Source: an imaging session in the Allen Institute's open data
# Six cells against the crowd: inhibition in the visual cortex of a mouse that works, then runs

Most inhibitory neurons in this patch of primary visual cortex rose and fell together. They became active when the mouse moved and went quiet after it earned water. Six cells near the top of the cortex tended to do the opposite of their neighbours, in close step with one another. When these six burst at the start of a run, the surrounding interneurons switched on about three seconds late, while interneurons only 100 to 200 µm deeper switched on as usual.

The mouse also supplied an experiment of its own. After 35 minutes of work it abandoned the task and took to running. That split helps to separate the inhibitory activity that comes with seeing from that which comes with working for water.

## The circuit and the experiment

Cortical inhibition comes from several families of interneuron. From other work, parvalbumin cells restrain the firing of excitatory neurons, somatostatin (SST) cells inhibit dendrites and other interneurons, and VIP cells mainly inhibit SST cells. VIP and neurogliaform cells are concentrated near the surface. Here all families could carry the calcium indicator jGCaMP8s, so they were seen together but cannot be told apart. Every family name attached to a cell below is a guess.

The subject was a 15-week-old female, head-fixed on a wheel, at an early stage of training in change detection. A stationary grating stayed on the screen and turned by 90 degrees at unpredictable moments, 263 times in an hour, typically 11 s apart. Eleven changes came with free water. On the rest, a lick within a second earned water (a hit). Premature licks postponed the change, cutting short two-thirds of the early trials. Still, in the first 35 minutes the mouse caught 125 of 135 changes, with a median delay of 0.60 s, and licked at only 3 of 20 sham changes, when nothing happened on the screen. Afterwards, having earned about 1.3 ml, it caught 11 of 117, some perhaps by accident, since most late licks registered during sprints. Its mean speed rose from 6.5 to 27 cm/s.

Eight planes were imaged about 11 times a second. The account rests on the 281 of 464 cell bodies that stayed well inside the field of view. "Upper" cells are the 153 at 34–160 µm, roughly layer 1 and upper layer 2/3. "Deep" cells are the 95 at 250–304 µm. The other 33 lay between. Activity is fluorescence as a percentage above baseline (ΔF/F), and changes are given in percentage points, with standard errors after a ± sign.

## Six cells oppose their neighbours

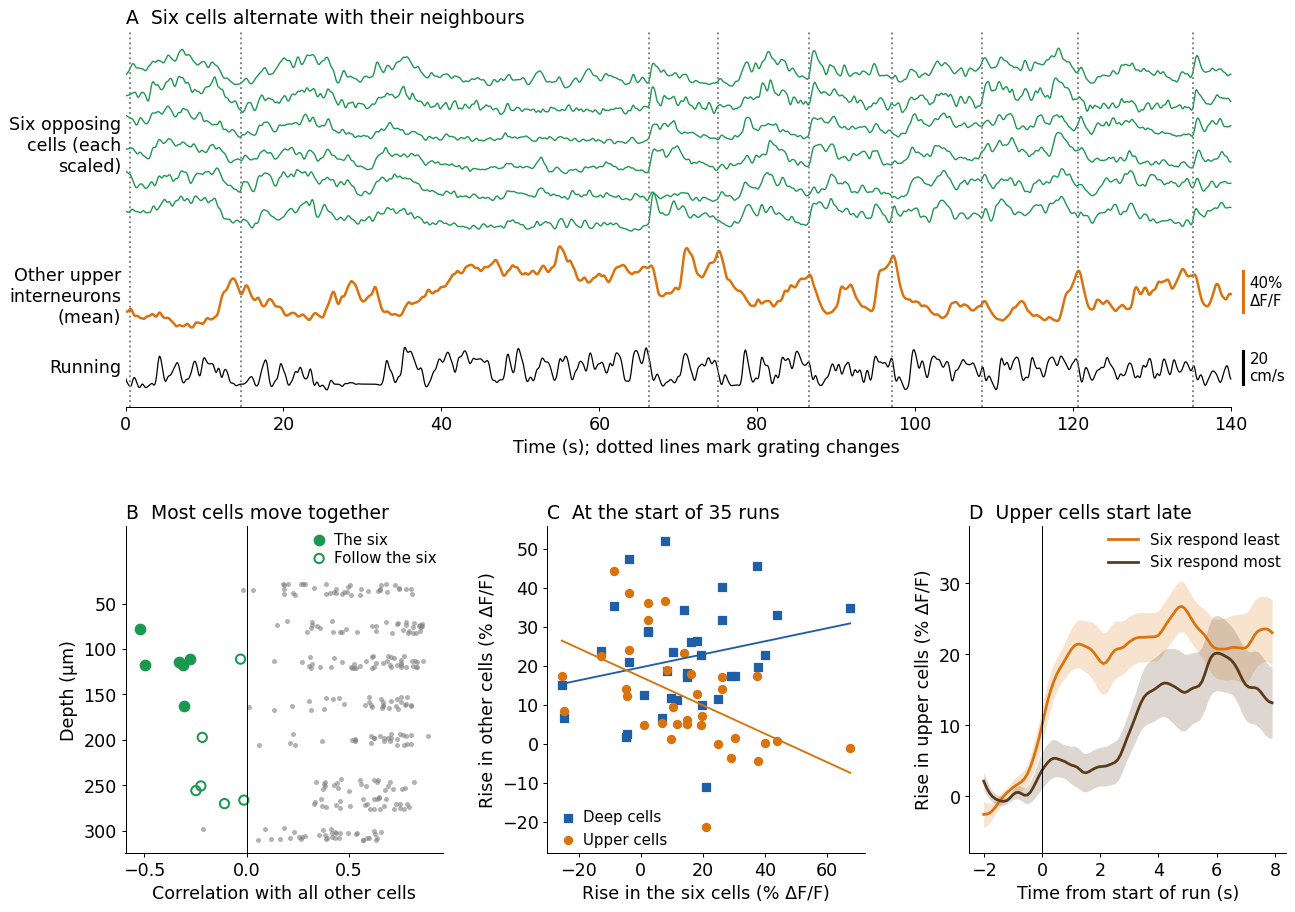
While the mouse worked, the typical interneuron had a correlation of 0.61 with the average of all the others. One shared fluctuation accounted for 36% of the population's variance. Six cells, all at 76–160 µm and making up 4% of the upper cells, had correlations of −0.28 to −0.52 (panel B). The same six stood out in each half of the working period. They alternated with their neighbours in episodes lasting seconds to tens of seconds (panel A), and faster fluctuations showed no opposition.

The six behaved as a team. They were separate cell bodies, up to 213 µm apart, yet every pair correlated at 0.61–0.74. In the last 26 minutes, which played no part in picking them out, their mean pairwise correlation was still 0.74, against 0.25 for a typical pair of other upper cells. A handful of other cells, mostly at 200–270 µm, followed them more loosely, so the team may extend deeper. The six were also strongly visual. A grating change raised them by 22 points, three times as much as the other upper cells.

As a group they correlated at −0.59 with the other upper cells, where chance lay within ±0.11. Allowing for running, licking and the stimulus did not weaken that value. It was still −0.41 in fluorescence uncorrected for background, although the tissue immediately around the six followed the majority (+0.74). After the mouse quit, the opposition weakened to −0.31 (about −0.1 uncorrected), and only two of the six still clearly opposed the whole population.

A likely mechanism is mutual inhibition, though opposite responses to a shared input would look similar. SST and VIP cells are known to inhibit each other, and high-contrast drifting gratings drive SST cells while suppressing many VIP cells (eLife 2020, PMC7591255). My guess is that the six are SST cells, set in a crowd rich in VIP and neurogliaform cells. The timing does not put the six in command, however. During the task, swings in the crowd tended to precede the opposite swings in the six by about a second.

## A run does not always switch on the upper cells at once

The opposition also showed on the 35 occasions when the mouse set off after at least 2 s of rest with no grating change nearby (panels C and D above). On the 18 starts when the six cells responded least, the other upper cells rose by 20 ± 3 points over the first 2.5 s. On the 17 when the six responded most, the upper cells rose by just 4 ± 2. They had largely caught up 4–7 s into the run. Deep cells rose by a similar amount either way, 21 and 23 points.

Across starts, the rank correlation with the six was −0.63 for upper cells and +0.21 for deep cells. The upper value depends on what counts as a start, mostly lying between −0.4 and −0.7, and it held both during and after the task. Sluggish running did not explain it, for the starts that left the upper cells behind were if anything faster. Smaller movements showed no reliable relation.

The screen may help decide which side wins. The six rose by 20 points when a run began in front of vertical stripes and by 8 in front of horizontal ones, a borderline difference. They were about twice as active with vertical stripes even at rest, so running may simply amplify that preference. Alternatively, head-fixed mice move their eyes almost entirely horizontally (eNeuro 2023, PMC10506534), which would sweep vertical stripes across the retina and leave horizontal ones nearly unchanged. Such a jolt could recruit the six, which would then hold their neighbours down. Both ideas are guesses.

## The burst at a change outlives the mouse's interest

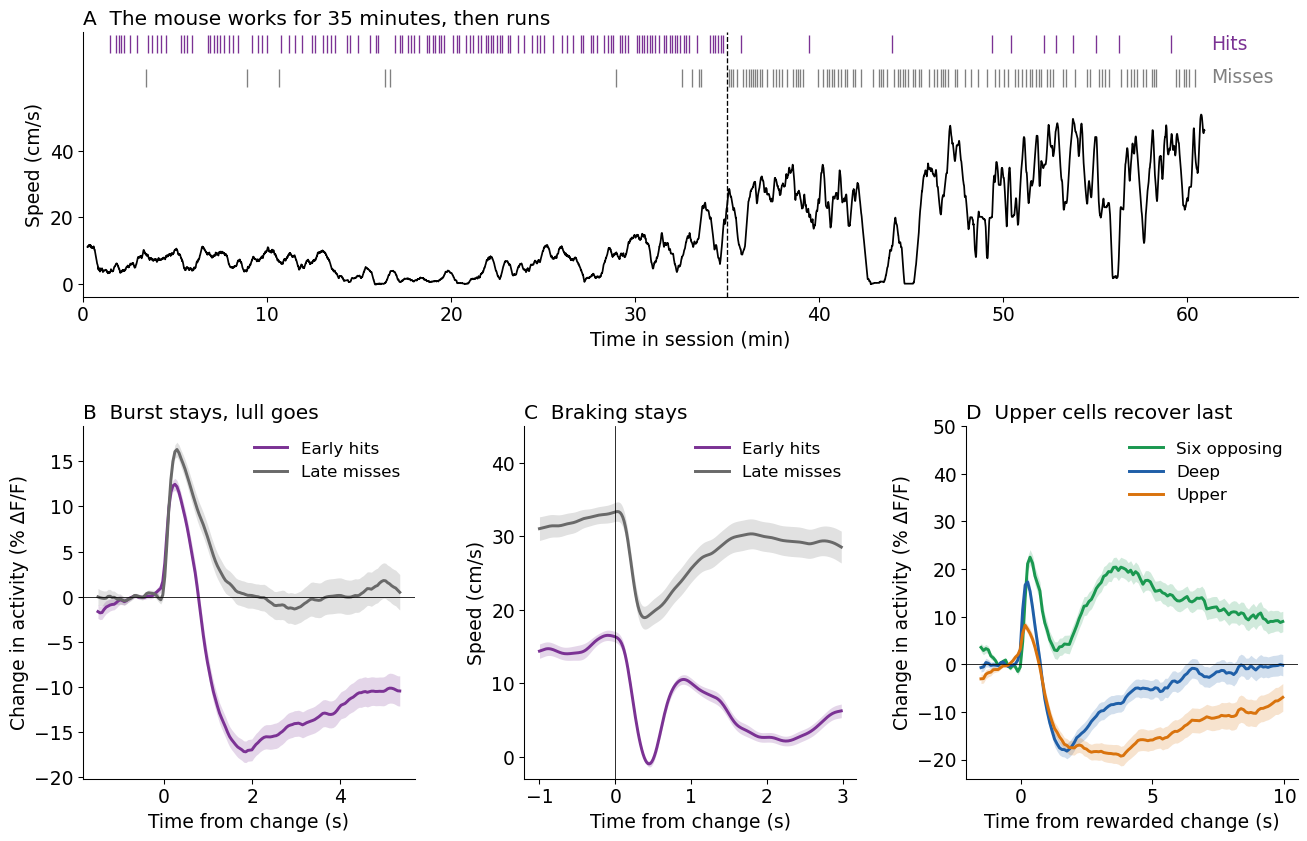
A grating change excited 233 of the 281 cells (83%) and suppressed 18. The population peaked about 0.26 s after the change. Over the first 0.6 s deep cells rose by 18 points and upper cells by 8, while sham changes moved the population by about 1. The depth gradient fits stronger feedforward drive near layer 4, where input from the thalamus arrives.

Quitting the task did not weaken this burst (panel B). It averaged 10 points on early hits and 14 on late misses. The difference vanished (0.4 ± 1.2 points) once prior activity, speed and time in the session were allowed for. The burst was smallest in the first ten minutes, at 4 points, when the mouse was performing well. It measured 12 points in the ten minutes before the mouse quit, 17 in the ten after, and 12 again in the last quarter of an hour.

The mouse's legs showed that it still saw the changes (panel C). On early hits that found it running, it braked from 16 cm/s to a standstill. On comparable late misses it braked from 33 to 20 cm/s, shedding more than 5 cm/s on 58 of 65 such trials, compared with 5 of 20 sham changes. In both periods the braking was half complete at 0.22–0.23 s, long before a lick would come.

These misses were therefore mostly failures to collect water, probably through satiety. The visual signal reached the interneurons and the motor system, and what lapsed was the step from signal to lick. The braking could be a learned habit or an innate arrest at a sudden event. It need not pass through these cells, since the size of their burst did not reliably predict either the depth of braking or the delay to the lick.

## Reward is followed by a lull, longest near the surface

The large difference between hits and misses came after the burst. From 1.5 to 4 s after an early hit, 222 cells (79%) fell below their previous level and only 18 rose above it. The population dropped by 15 ± 1 points, about half of its pre-change signal. It hardly moved after late misses (−0.3 points) or sham changes (−1.4), and it rose by 5 points after unrewarded premature licks.

The layers recovered at different rates (panel D above). The first bout of licking ended about 1.7 s after the change, and running had half recovered by 2.8 s. Deep cells followed the legs and were halfway back at 3.3 s. Upper cells stayed near their lowest until almost 4 s and were not halfway back until roughly 8 s. The six opposing cells mirrored them, with a second peak near 4 s. With changes typically 11 s apart, upper inhibition spent much of the working period recovering from the last reward.

Pausing to drink explains part of the lull. Allowing for running, prior activity and time in the session halved the gap between hits and misses, to 7.5 ± 2.4 points. On 41 hits when the mouse was already still and the cells already quiet, they fell by less than 1 point, against 22 points on the other hits, but they had little room to fall. The 17 rewards delivered after the mouse had quit, six of them free, were followed by an uncertain dip of 5 ± 3 points.

The lull may be the withdrawal of an ongoing drive, perhaps arousal or expectation that ends when water arrives, although active suppression would look the same. It contrasts with the cortex-wide excitation of VIP cells by reward in an auditory task (eLife 2022, PMC9683790). A brief reward response could be hidden here in the tail of the visual burst, but lasting excitation was the exception.

## Most cells report that the mouse is running, not how fast

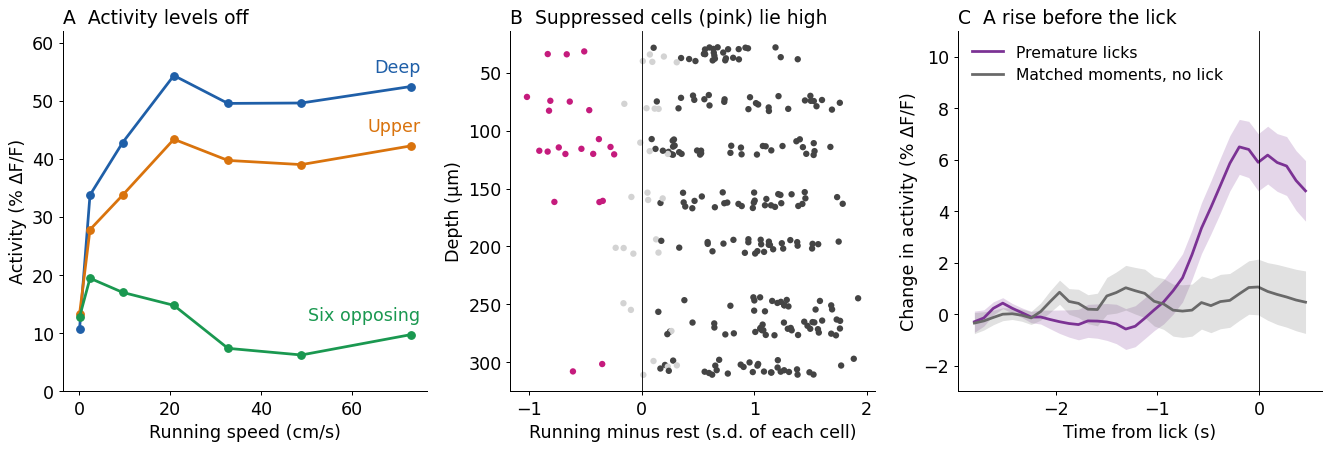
The late sprints, which reached 100 cm/s, exposed the whole range of the running signal. Running raised activity in 230 cells (82%). The population stood at about 12% ΔF/F at rest, 46% at 15–30 cm/s and 43% above 50 cm/s. Much of the rise came with the slowest movement, and beyond about 20 cm/s there was no further gain (panel A). Only a minority of cells told a sprint from a moderate run, some rising and some falling.

Running suppressed 22 cells (8%), and 20 of these were upper cells (panel B). Only two belonged to the opposing six, so disagreeing with the crowd and preferring rest are largely separate traits. Each cell's response to running was much the same during and after the task (correlation 0.83 across cells).

A signal that comes on with movement and then levels off suggests a change of brain state, such as a rise in acetylcholine. In other work, interneuron subtypes differ in their state dependence in line with their excitatory and inhibitory acetylcholine receptors (Nature 2022, PMC9279161). That could account for a stable minority with the opposite sign. Saturation of the indicator might also contribute to the plateau.

## Interneurons stir before a premature lick

With nothing changing on the screen, the population began to climb about 0.8 s before an isolated premature lick (panel C above). Across 135 such licks it rose by 4.7 points. At moments without a lick, matched for earlier running and for time since the last change and last lick, it rose by 0.5 points (p < 0.001). Both upper and deep cells took part, but the six opposing cells contributed little.

About a third of these licks came from rest, and there the rise was clearest, about 7 points above matched moments. When the mouse was walking, the wheel began to slow about 0.6 s before the lick, yet the cells still gained 2–3 points on matched moments. The rise probably reflects arousal or a copy of the command to shift posture and lick. Because the body was often already adjusting, it is no evidence that visual cortex starts the action. On real changes, prior activity did not predict how soon the mouse licked, once speed and time in the session were allowed for.

## Inhibition holds a lasting imprint of a motionless grating

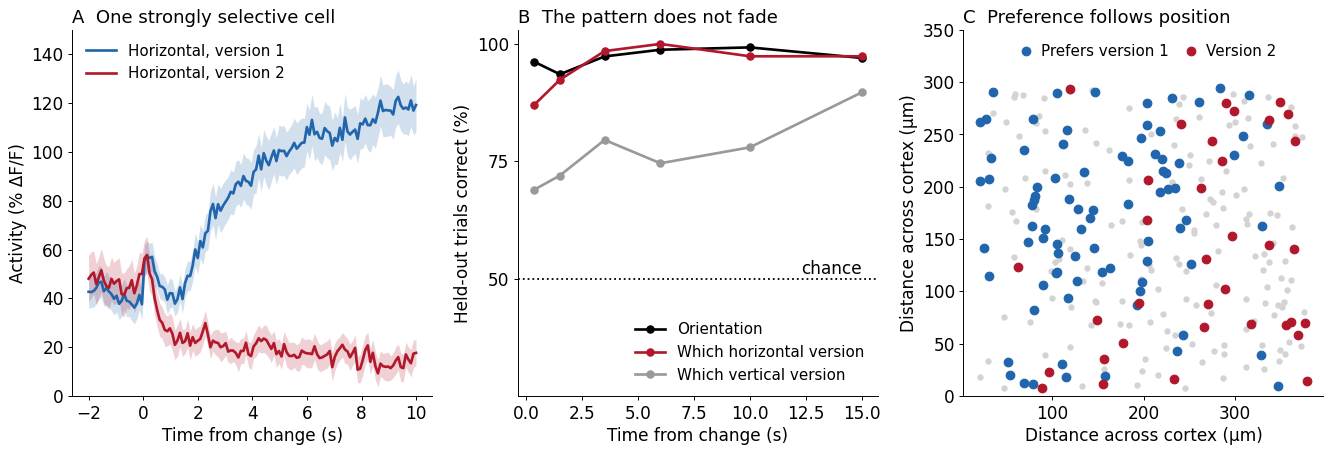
Beneath these shared swings, the cells kept reporting what was on the screen. Between 2 and 5 s after a change, with running allowed for, 92 cells (33%) distinguished the two orientations, and 75 of them preferred vertical. The population identified the orientation on 97% of held-out trials. It still did so on 97% at 14–16 s, in the 67 trials that lasted that long (panel B). Running and licking alone gave 51%, which is chance.

More surprisingly, the cells cared about more than orientation. Each grating came in two versions rotated by 180 degrees, which leaves the orientation the same and presumably shifts the light and dark bars. The two horizontal versions were told apart by roughly 90–120 cells, depending on how slow swings are allowed for, about as many as distinguished horizontal from vertical. The population separated them on 98% of trials. In the deep cell in panel A, a strong example, the difference went on growing for many seconds. The two vertical versions were less distinct, separating about 70 cells and 80% of trials.

Preference between the horizontal versions followed position in the cortex (panel C). In one outer third of the field, 48 of 50 selective cells preferred the first version. In the opposite third, about 225 µm away, only 8 of 26 did. The gradient ran the same way in all eight planes. It was stronger still in the inhibitory fibres between the cells, but the cell bodies kept it even when that background was subtracted in full.

The probable cause is the map of visual space, which was not measured here. Interneurons are known to pool input from nearby excitatory cells. Pooling blurs orientation preference, which is intermingled in the mouse, but preserves location, which neighbours share. A patch of interneurons would then report whether a light bar, a dark bar or an edge covers its part of the scene. Horizontal eye movements would smear that imprint for vertical stripes and spare it for horizontal ones, though where the bars happened to fall could equally explain the difference.

## The previous grating leaves a short trace

After a horizontal grating gave way to a vertical one, the pattern marking which horizontal version had been shown faded quickly. It retained 40% of its strength at 0.5–1 s, 13% at 2–4 s and essentially none by about 5 s. It kept its original sign as it faded, so the slow clearance of calcium may explain much of it. Some other, weaker trace remained, because activity at about 5 s still identified the earlier version on 72% of trials. Slow adaptation is a plausible source.

How long the previous grating had stood, from 5.5 to 52 s, had little bearing on the size of the next burst (rank correlation 0.01). Whatever resets the burst seems largely to finish within the shortest interval. A hit, through its lull in the upper cells, left the larger and longer mark.

## What this session can and cannot say

In this one mouse, deep interneurons tracked the screen and the legs closely. Upper interneurons had a slower life of their own, staying low for many seconds after reward and trading activity with a small, coherent opposing group. These are correlations, with no excitatory cells, pupil size or eye position to set beside them. The labels vertical and horizontal assume the usual convention for grating angles. Work and idleness each came as one block, while running increased and focus drifted by up to 8 µm, so comparisons between the two are less secure than the second-by-second results. The clearest prediction is molecular: the six opposing cells should prove to be a single type, most likely one that expresses somatostatin.

